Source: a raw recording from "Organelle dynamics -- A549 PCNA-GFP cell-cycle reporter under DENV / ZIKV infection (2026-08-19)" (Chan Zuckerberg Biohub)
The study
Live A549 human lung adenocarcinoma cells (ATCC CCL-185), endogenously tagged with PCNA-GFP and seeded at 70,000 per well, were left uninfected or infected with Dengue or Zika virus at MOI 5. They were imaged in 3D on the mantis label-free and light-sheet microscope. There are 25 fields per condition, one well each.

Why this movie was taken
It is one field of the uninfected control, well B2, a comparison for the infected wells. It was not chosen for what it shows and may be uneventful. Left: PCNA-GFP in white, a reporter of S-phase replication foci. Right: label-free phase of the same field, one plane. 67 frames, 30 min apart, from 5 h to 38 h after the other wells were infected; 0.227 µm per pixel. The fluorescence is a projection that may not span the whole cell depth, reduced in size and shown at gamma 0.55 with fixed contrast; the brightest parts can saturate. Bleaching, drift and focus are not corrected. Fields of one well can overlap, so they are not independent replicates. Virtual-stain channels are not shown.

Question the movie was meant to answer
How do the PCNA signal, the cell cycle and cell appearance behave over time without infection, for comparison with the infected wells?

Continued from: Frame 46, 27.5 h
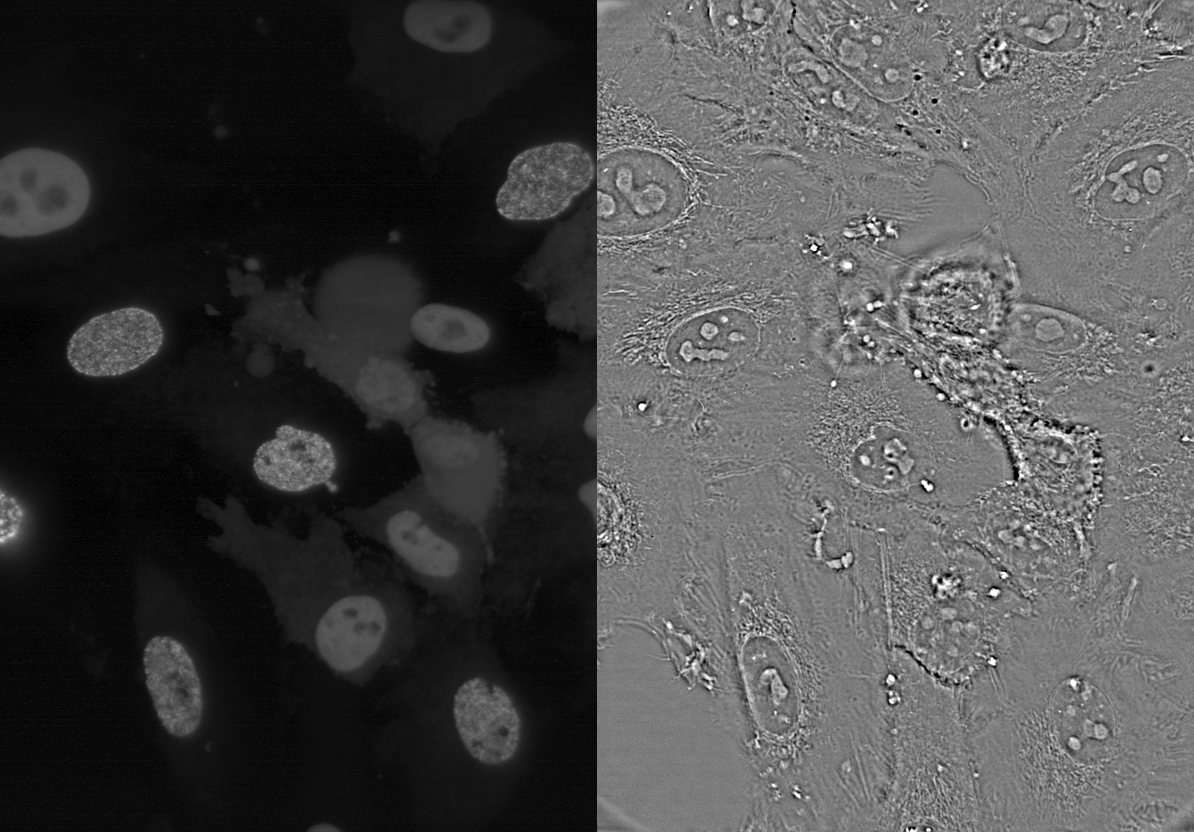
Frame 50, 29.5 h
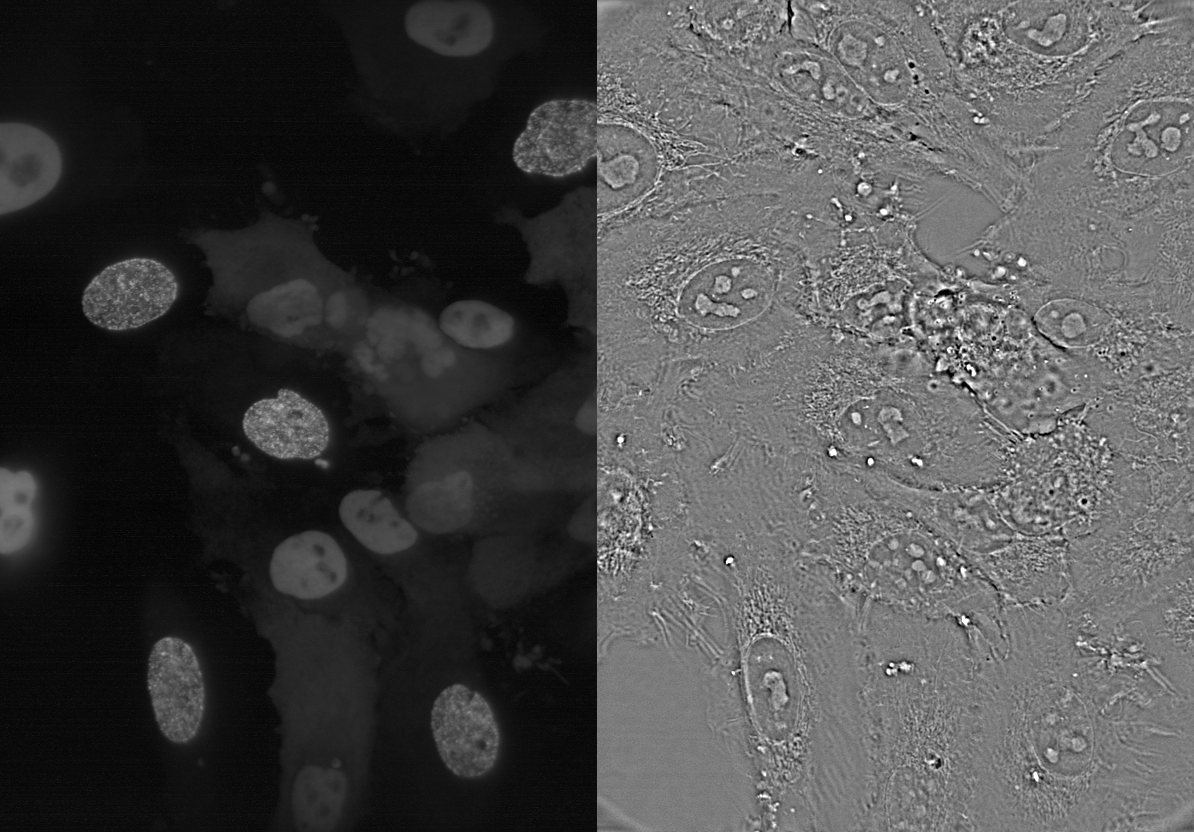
The long-arrested cell leaves mitosis without dividing properly. It is still a single sphere at 28.0 h, at least 12.5 h after losing its nuclear outline. By 28.5 h it has parted into a small round body and a much larger, irregularly spreading one. From 29.0 h a cluster of unequal, PCNA-enriched lobes appears in the large part, and one PCNA-enriched compartment in the small part. By 29.5 h the large part is flatter and plainly multilobed or multinucleate. Nuclear envelopes have probably rebuilt around scattered chromosome groups, after mitotic slippage or a grossly unequal cleavage; the small body favours at least some abnormal cleavage. Its vesicle-rich body leaves early death possible.

The upper daughter of the 27.0 h division proceeds normally beside it, importing PCNA into its nucleus and extending a broad lamella.

The left-edge nucleus loses its large late-S clusters between 28.5 and 29.5 h, becoming diffuse as it enters G2; the other S-phase nuclei stay speckled. From below, a thin PCNA-filled process widens into a sheet, followed by a dim nucleus by 29.0 h, perhaps a new daughter from a division out of view, since a G2 nucleus had left by the bottom edge about an hour earlier.

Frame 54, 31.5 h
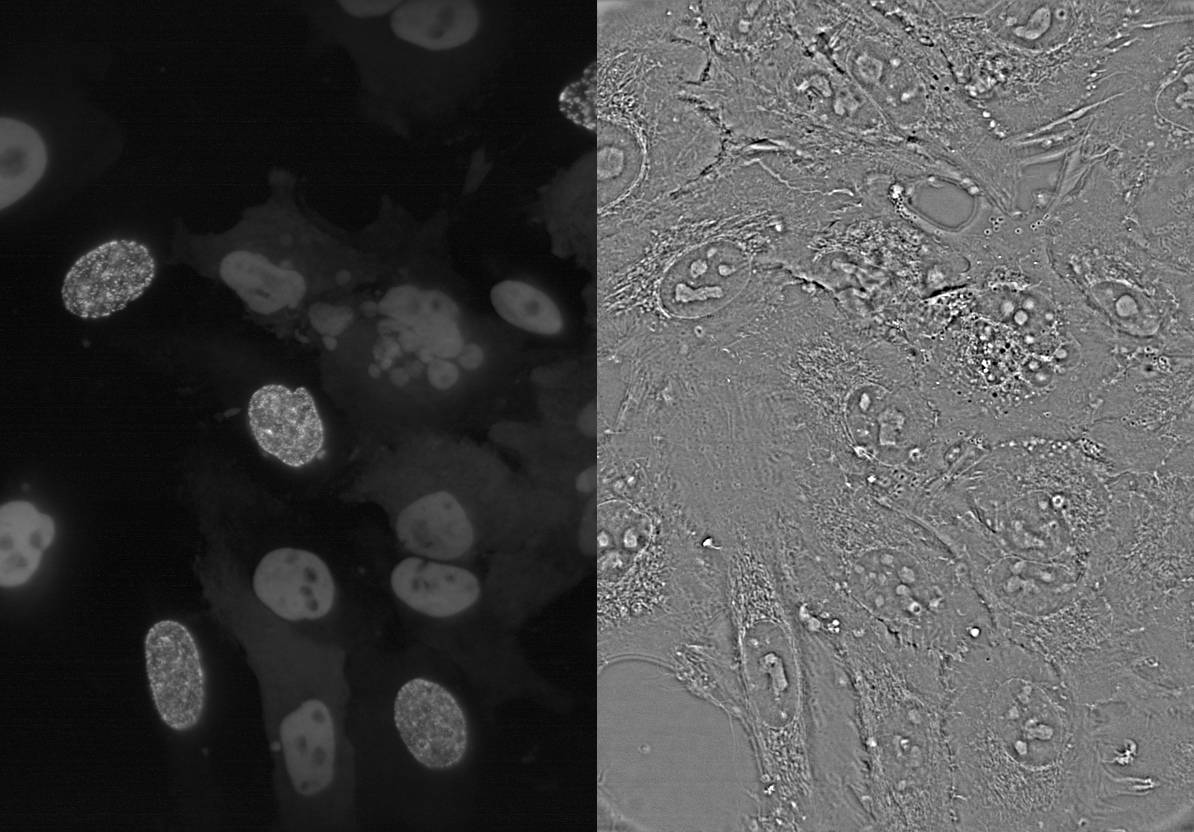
The long-arrested cell survives its exit from mitosis and returns to interphase with a badly fragmented nucleus. Its blurred lobes resolve by 30.0 h into separate round bodies. By 31.5 h a large lobed nucleus with nucleoli sits among many small, PCNA-filled bodies, probably micronuclei formed around stray chromosome groups. These bodies hold more PCNA than the flattened cytoplasm, so import probably works, and their persistence argues against immediate death. The small body that parted from it at 28.5 h persists beside it as a PCNA-rich fragment, so the exit probably combined slippage with a very unequal cleavage.

A dim nucleus lower down, the second daughter of the 27.0 h division, gains PCNA and a sharp outline as its blebbed cell flattens, apparently more slowly than its sister. The nucleus arriving from below also brightens, fitting early G1.

In the upper-left and central nuclei, foci become brighter and coarser by 31.0 to 31.5 h, so both are probably reaching mid S. The two lower nuclei stay more finely speckled, still roughly in step about 9 h into S.

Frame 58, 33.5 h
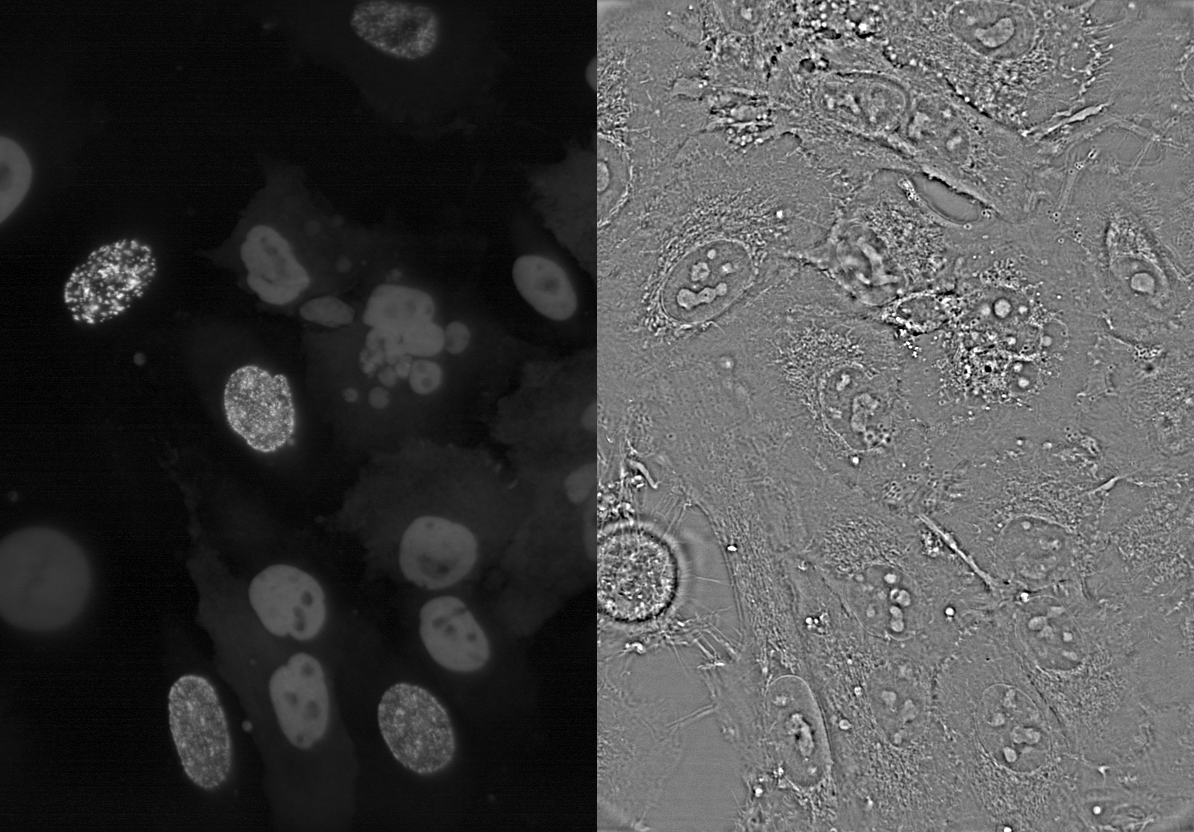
The lower left-edge cell commits to mitosis. Its lobed nucleus, with nucleoli and bright diffuse PCNA, is intact at 33.0 h; by 33.5 h the cell is a sphere on retraction fibres with dimmer PCNA throughout, so the nuclear envelope has broken down. If this is the cell that left S by 29.5 h, its G2 lasted about 4 h. No metaphase plate is visible yet.

Elsewhere, cells cross other boundaries. The upper-left nucleus moves into late S, its foci merging into fewer, brighter clusters from 32.5 h. The upper right-edge nucleus loses its coarse foci between 32.0 and 32.5 h, probably entering G2, though only its edge is in view. The top nucleus goes from diffuse at 33.0 h to speckled at 33.5 h, probably firing its first origins. The central nucleus and the lower pair remain densely speckled, the pair after about 11 h.

The slipped cell keeps its lobed nucleus and micronuclei for another 2 h, all with diffuse PCNA: it is surviving, with no sign of replication.

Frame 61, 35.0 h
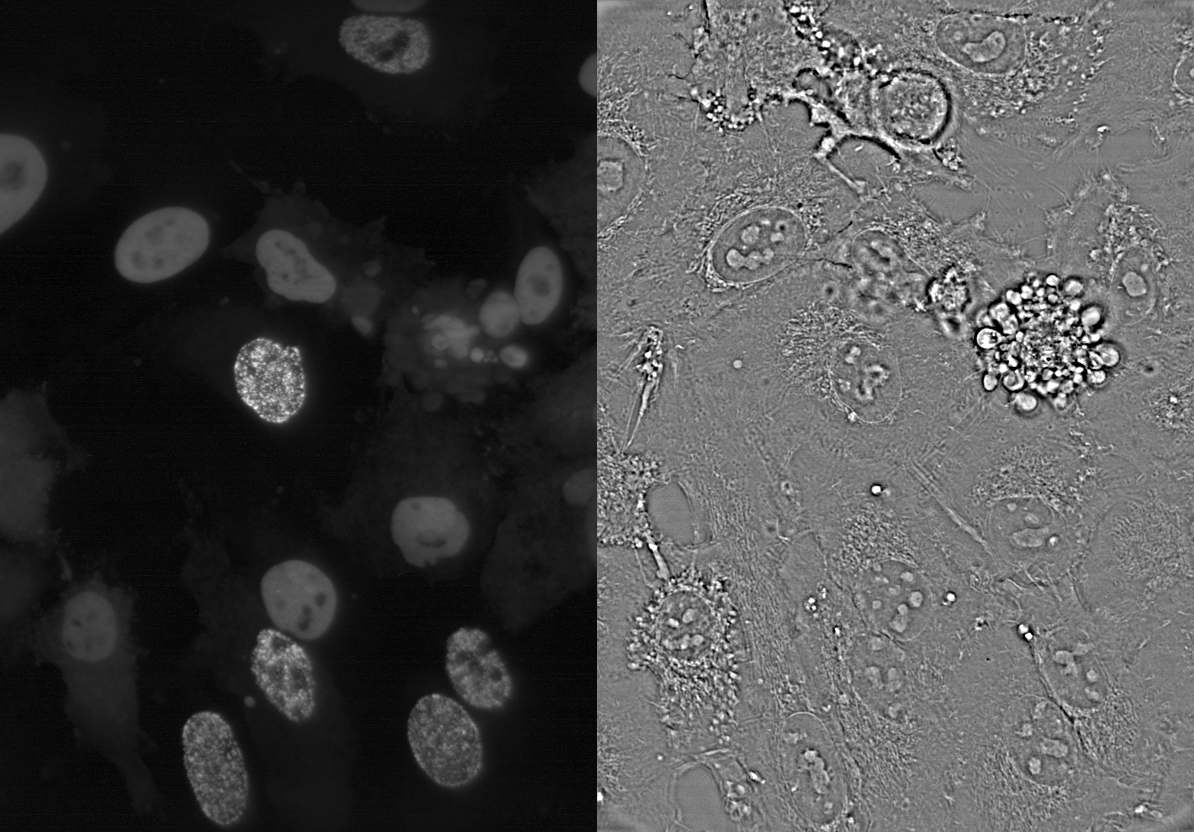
The cell that left its mitotic arrest undivided now appears to die, probably by apoptosis, about 6 h later. It is still flat at 34.5 h, with its lobed nucleus and micronuclei intact, though the fragment beside it has already shrunk and turned granular. By 35.0 h its body has contracted into a cluster of large blebs, and its nuclei have collapsed into blurred, uneven PCNA patches. DNA damage or chromosome imbalance could be the trigger, but no death marker confirms this.

The left-edge sphere divides normally by 34.0 h; PCNA-enriched nuclei return by 34.5 h as the daughters spread. The upper-left nucleus, the lower daughter of the 10.0 h division, loses its late-S clusters by 34.5 h and is diffuse by 35.0 h, entering G2 after about 14.5 h of S. Two lower nuclei enter S, with foci distinct by 34.0 and 34.5 h. They are not sisters: the right-hand one was born at 24.5 h, giving a G1 of about 9.5 h, and the other crawled in from below. The central nucleus's foci coarsen after 13 h of S.

At the top, a PCNA-poor cell rounds up, so mitosis or detachment is possible.

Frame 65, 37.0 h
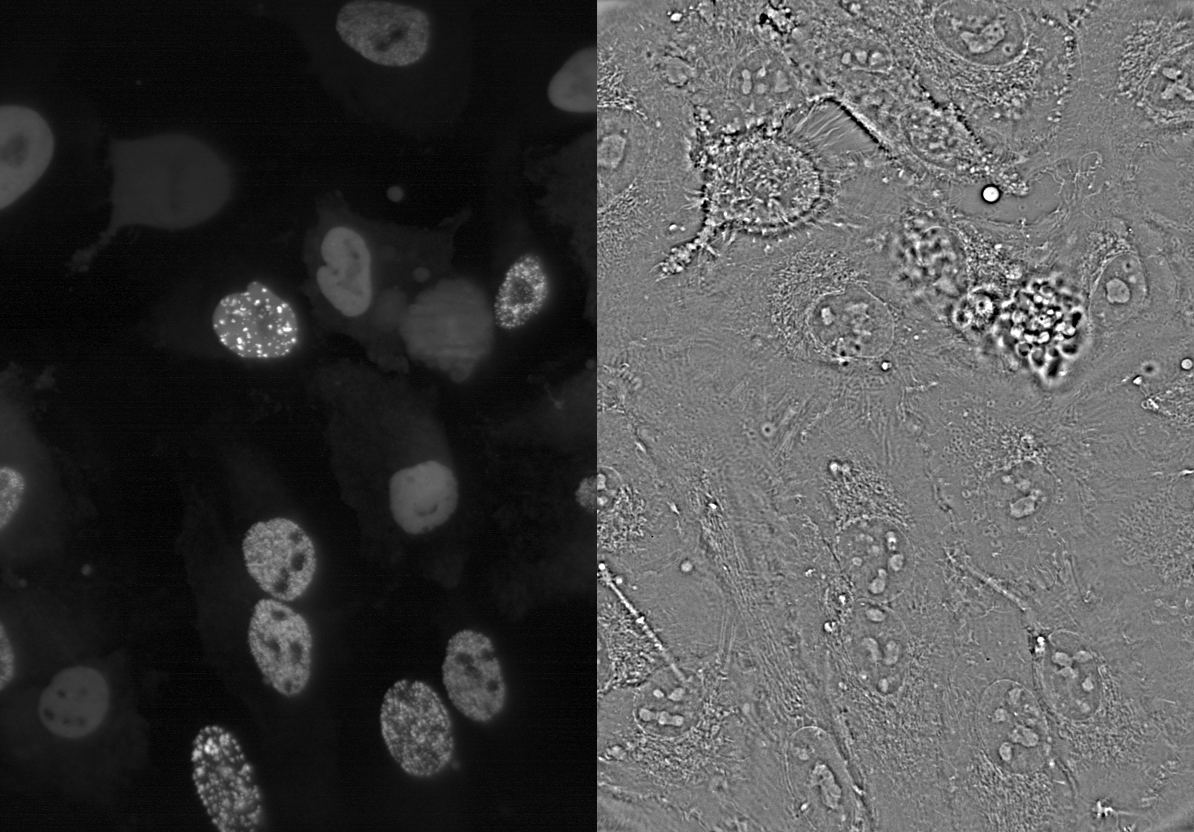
The upper-left cell enters mitosis, about 27 h after its own birth at 10.0 h. Its nucleus is intact at 36.5 h; by 37.0 h the cell is drawn in on retraction fibres, with dim PCNA throughout and a faint PCNA-poor band, probably the forming metaphase plate. Its G2 lasted only about 2 to 2.5 h, after roughly 10 h of G1 and 14.5 h of S.

The central nucleus nears the end of S after about 15 h. Its foci coarsen into clusters by 36.0 h, then thin by 37.0 h to a few bright spots over diffuse PCNA, as most clamps are apparently unloaded. The bottom nucleus also coarsens. The lower central nucleus, diffuse at 35.0 h, is full of foci by 35.5 h, so its origins fired within about 30 min; its sister from the 24.5 h division began about 1.5 h earlier. The small right-hand cell that passed the arrested sphere switches between 36.5 and 37.0 h. Diffuse since it came into view at 12.0 h, it has ended a G1-like wait of at least 24.5 h.

The blebbed dying cell shrinks to a compact mass. PCNA spreads evenly through it from 36.0 h, suggesting nuclear compartments have failed, which strengthens the death reading. The PCNA-poor top cell re-spreads by 36.5 h, arguing against detachment; whether it divided is unclear.

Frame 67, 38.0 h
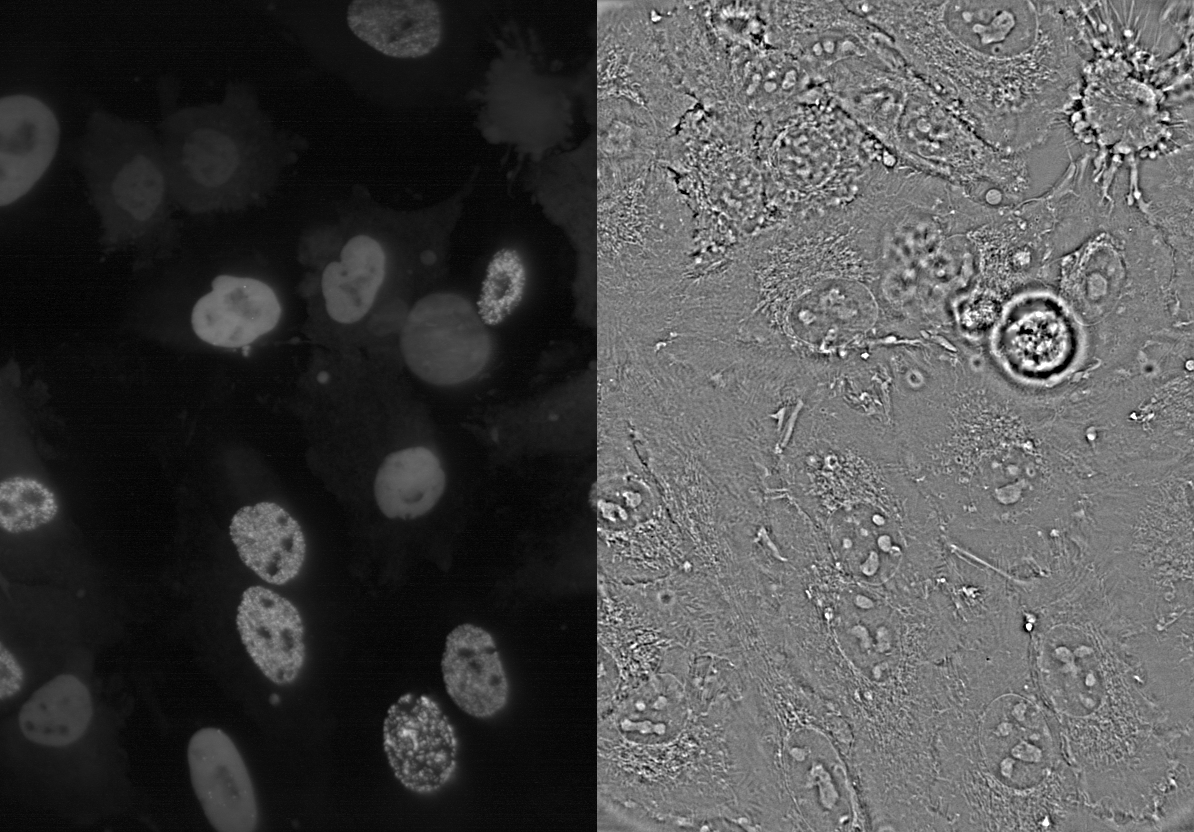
The upper-left cell completes mitosis, while two nuclei leave S phase. By 37.5 h that cell has split into two blebbing bodies, supporting the metaphase-plate reading; by 38.0 h both daughters are spreading and faint PCNA-enriched nuclei reappear, so import has resumed. The central nucleus loses its remaining large clusters by 37.5 h and is almost uniformly diffuse, entering G2 after about 15.5 h of S. The bottom nucleus follows, reduced to edge spots at 37.5 h and diffuse by 38.0 h, also after about 15.5 h. The lower-right nucleus coarsens, moving deeper into S.

At the upper right edge, another cell rounds up on retraction fibres by 37.5 h and becomes a smaller, heavily blebbed body by 38.0 h, probably one daughter with its sister out of view. It is the sister of the upper-left cell: both were born at 10.0 h and reach mitosis within about half an hour of each other, although its S phase was shorter (about 13 h) and its G2 longer (about 5 h).

The dying cell loses its blebs and becomes a smooth sphere, possibly by late swelling. It still holds PCNA, so gross rupture is unlikely. Most cells seen here kept cycling without virus, but this control also contains an arrest with death and, at the left edge, a nucleus still diffuse and undivided 30.5 h after its S phase.

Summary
PCNA reports the cell cycle through its location. It is diffuse in G1, gathers in many fine foci as origins fire, forms fewer, larger clusters in late S, and disperses again in G2 as clamps are probably unloaded. At envelope breakdown it fills the cell, then returns to the daughters' rebuilt nuclei. These unsynchronised A549 cells ran this cycle repeatedly, with divisions complete by 10.0, 15.5, 24.5, 27.0, 34.0 and 37.5 h. Two sisters born at 10.0 h can be followed through a whole cycle of about 27 h: G1 9.5–10 h, S 13 and 14.5 h, G2 about 5 and 2.5 h. Two other nuclei spent about 15.5 h in S. G1 was 6.5–7 h in one sister pair, 9.5–11 h in another, and over 11 h in a third. G2 was usually 2–5 h, and normal mitosis took roughly 1–2 h from rounding to daughters. Two cells broke the pattern. One lost its nuclear outline by 15.5 h, stayed rounded until 28.0 h, parted very unequally with a fragmented nucleus, then apparently began dying at 35.0 h. Another left S by 7.5 h and never divided. The compact cell disappeared by about 17.0 h.

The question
Partly answered. Without infection, PCNA moves through a recognisable cycle, and most cells stay flat and keep dividing. Fine foci are clear at 20.5 and 29.5 h, late clusters in the lower-right nuclei at 20.5 h, diffuse PCNA at 14.0 h, and new daughters at 38.0 h. Rounding, blebbing, cytoplasmic PCNA, micronuclei and death also occur here, so none alone would indicate infection. In another field of this well, a cell with three nuclei replicates in all three and is in three parts at 38.0 h, so faulty division is not confined to one cell. Phase durations carry an error of about 30 min at each end and come from few cells; some lineages at the edges are uncertain, and there is no DNA or death marker. Uncorrected bleaching and projection depth limit intensity comparisons. No comparison with infected wells was made.

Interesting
1. Mitotic delay of about 13 h, fragmented nucleus, then death. The cell had already spent at least 10 h in apparent G2. The delay is clear, slippage with unequal cleavage probable, and the cause unknown; damage carried over from G2 or light exposure could contribute. Test with H2B, tubulin and 53BP1 reporters, a caspase dye, and lower light doses.

2. A nucleus that stays diffuse and undivided for 30.5 h after S phase. It keeps two pinpoint PCNA spots until about 18.5 h, then none, and can be followed to the left edge at 38.0 h. In RPE1 cells, DNA damage in G2 can make cells skip mitosis and arrest in a tetraploid, G1-like state through p53 and p21 (PMC12316910). Unfinished replication could do the same here. Confidence is high for the delay, low for the cause. Test with cyclin A and B1, 53BP1 and p21 reporters, plus DNA content.

3. Sisters enter S nearly together: 19.5 and 20.0 h, 22.0 and 22.5 h, 34.0 and 35.5 h, while G1 differs more between pairs. In RPE1 cells, sister G1 lengths and p21 levels are correlated (PMC5364389), so inherited p21 state is one explanation. A probable sister pair from the left edge breaks the rule: one enters S at 22.5 h and the other only at 37.0 h. Confidence is good for the three lineages, but three pairs are too few to generalise. Test by tracking many sister and unrelated pairs with p21 and CDK2 reporters.

